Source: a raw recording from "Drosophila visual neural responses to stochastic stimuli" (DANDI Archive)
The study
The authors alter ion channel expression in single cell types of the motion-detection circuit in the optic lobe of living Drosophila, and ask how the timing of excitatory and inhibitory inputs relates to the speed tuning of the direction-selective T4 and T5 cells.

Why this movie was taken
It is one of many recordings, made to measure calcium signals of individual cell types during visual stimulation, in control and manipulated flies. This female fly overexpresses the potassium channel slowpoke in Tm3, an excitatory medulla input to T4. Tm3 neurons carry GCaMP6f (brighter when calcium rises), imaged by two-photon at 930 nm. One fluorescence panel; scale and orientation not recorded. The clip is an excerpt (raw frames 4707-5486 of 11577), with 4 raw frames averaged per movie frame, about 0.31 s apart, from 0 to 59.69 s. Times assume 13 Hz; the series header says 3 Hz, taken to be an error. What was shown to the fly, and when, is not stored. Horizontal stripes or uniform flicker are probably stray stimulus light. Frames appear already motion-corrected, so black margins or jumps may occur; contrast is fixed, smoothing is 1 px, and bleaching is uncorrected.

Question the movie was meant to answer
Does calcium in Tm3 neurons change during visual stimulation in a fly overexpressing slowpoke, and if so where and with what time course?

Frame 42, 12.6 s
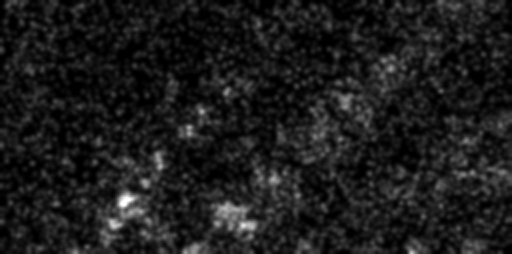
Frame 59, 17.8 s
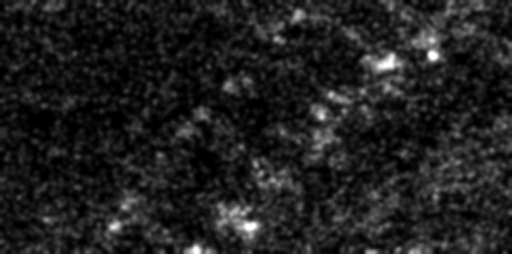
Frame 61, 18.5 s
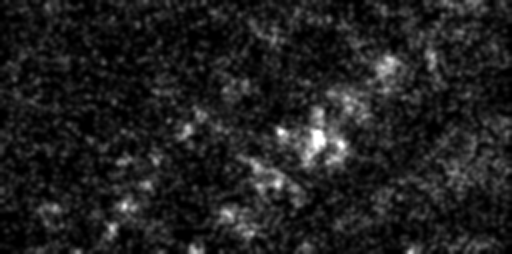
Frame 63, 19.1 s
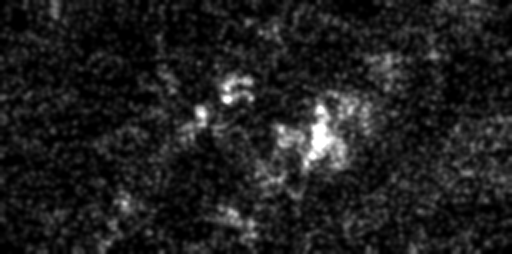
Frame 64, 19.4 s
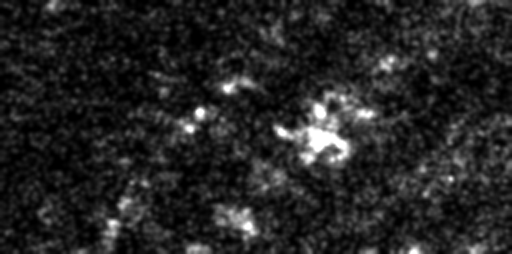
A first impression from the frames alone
The chain and the row may be two layers of the same columns: each chain segment tends to brighten with the arbor opposite it. Seen: the chain does not act as one unit. Its upper end (the varicosity my notes call 'beside the row') brightens with the central arbor at 19.1-19.4 s and 26.5-27.1 s, when the lower end does little. The lower end brightens with the lower arbor at 11.7, 13.5, 20.3, 49.8 and 51.1 s, when the central arbor is low or fading. Beads near the field edge beyond the chain are bright with the far-end arbor at 17.8 and 42.5 s. The offset from chain segment to partner arbor looks similar in the lower and central pairs. Known: a Tm3 cell branches in several medulla layers within about a column. Inference: the chain and row are different layers of one retinotopic array, and activity follows columns across layers. This would turn isolated flares into two readings of each column. A tilted depth shift could also couple the lower pair, but it explains the central pair poorly.

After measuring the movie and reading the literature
Two layers of Tm3 branches often brighten in register
In one living fly, 9 of 11 measured beads in one strip of Tm3 nerve branches brightened most with the branches roughly opposite them in a second strip, as expected if the two strips are different levels of the same nerve cells or of close neighbours.

Three things could not be tested: whether matched branches belong to one cell, what the fly saw, and how much the tissue moved in depth. One test partly went against the finding: strips outside the two layers also correlated with the row, and much of that was background shared along image rows.

A Tm3 neuron crosses the medulla and branches at several levels. A slice along such cells should show parallel strips in which matching places brighten together. In this fly, 9 of 11 chain beads correlated best with an arbor in matching order after edge, band and row background were removed: two with the lower arbor, two with the lower-middle, three with the central and two with the far arbor (r 0.27 to 0.66). Two beads had no partner. Of 35 bead events, 22 had a bright partner, against a chance rate of 12-20%; 13 did not.

Binning both strips gave a diagonal correlation matrix. It remained with the large flares cut and in each half, and fell from 0.536 at +60 px to 0.394 at +30 px on row correction. Single displacements vary, so correspondence is ordered, without a fixed offset. The between-layer strip kept a smaller peak (0.195), possibly from neurites or out-of-focus light.

Anatomy gives modest support. A visible fibre links one of nine pairs. Two strips joined by neurites appear in three other flies. Across five other movies only two support the activity match: the control, and weakly one slowpoke fly. The NaChBac match was not specific, the sloRNAi clip showed none, and a second slowpoke fly was weak and not retested.

Some of the reader's examples fail or are weak. At 51.1 s the arbor did not brighten; at 49.8 s the bottom edge brightened too; at 42.5 s the far arbor was weak. Depth movement may help couple the bottom pair but explains the central pair poorly, because the far arbor and edge were low during those flares. In the second flare the central arbor rose three frames before the beads, best read as two neighbouring cells.

Averaging and smoothing blur timing but cannot create pairs about 95 px apart. Row-shared light in the raw data can, and was corrected.

The nearest opened work, an EM connectome, describes Tm3 as multicolumnar and not aligned to single columns, so 'same cells or retinotopic position' is safer than 'same columns'. C2 and C3 have been imaged across several medulla layers. What is left as new is an activity match in one fly that anatomy predicts. The source paper could not be opened; its abstract does not report it.

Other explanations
1. Different cells at the same retinotopic position driven by one stimulus, rather than branches of one cell: included in the 78%, and not separable here. It predicts the same map. The visible fibre supports same cell in 1 of 9 pairs.
2. Tilted depth shift or motion as main cause: about 10%. For: edge blob high at 49.8 s; bead (114,225) falls from 0.42 to 0.24 on depth regression. Against: in-plane shift at most 2.6 px; central flare over 12 z with far arbor and edge low at frames 63 and 85-88. True z-motion could not be measured.
3. Stray light or row-wise noise shared by structures at the same image height: about 7% as main cause, shown as a contributor. Row correction lowers the diagonal and moves it from +60 to +30 px, and removes the false match outside the layers in 461 and 911; 9 of 11 pairings in the main movie survive.
4. Out-of-focus light or neurites bridging the strips: about 4% as main cause. The between-layer strip does peak (0.195 after correction), but seed maps show separate beads about 95-120 px from the arbors.
5. By-product of the two central flares or noise: about 1%. The diagonal remains without them.

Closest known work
Nearest opened: PMC5435463 (passages), EM connectome of T4 inputs. Same: Tm3 as L1-to-T4 relay with multicolumnar arbors. Differs: anatomy only, and it finds no precise correspondence of Tm3 processes in M10 to single columns, against the 'same columns' wording. Left as new: an activity-based pairing of two Tm3 strips in one fly, which the anatomy predicts.
PMC13211874 (passages): C2/C3 calcium recorded in M1, M5, M8, M9 with similar kinetics. Same: one columnar type responding in several layers. Differs: cell type; no bead-to-arbor pairing in the passages read.
PMC7515906 (passages): pan-neuronal medulla imaging by layer with cartridge-width structure. Differs: not Tm3, no cross-layer pairing in the passages read.
PMC6079023 (abstract only, not opened): Mi1 calcium in layers 8-10. Differs: cell type and question.

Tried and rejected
Uncorrected correlations replaced by depth-, flare-, shuffle- and row-background-controlled ones. Remote-peak search in seed maps: several lower beads peaked on chain neighbours or the field edge, so it does not prove lower pairing. Uncorrected cross-fly test: rejected because outside-layer strips also peaked; in particular the earlier support from NaChBac 116 is withdrawn. Off-layer strips: not clean in the main movie, reported as adverse. Strict constant displacement: rejected. Naming layers M1/M5/M9-10: rejected, orientation unknown. Excerpting and processing: 4-frame averaging and 1 px smoothing can blur timing and join adjacent pixels, but cannot by themselves pair beads about 95 px apart; stored motion correction was not reversible and z-motion was not measurable.

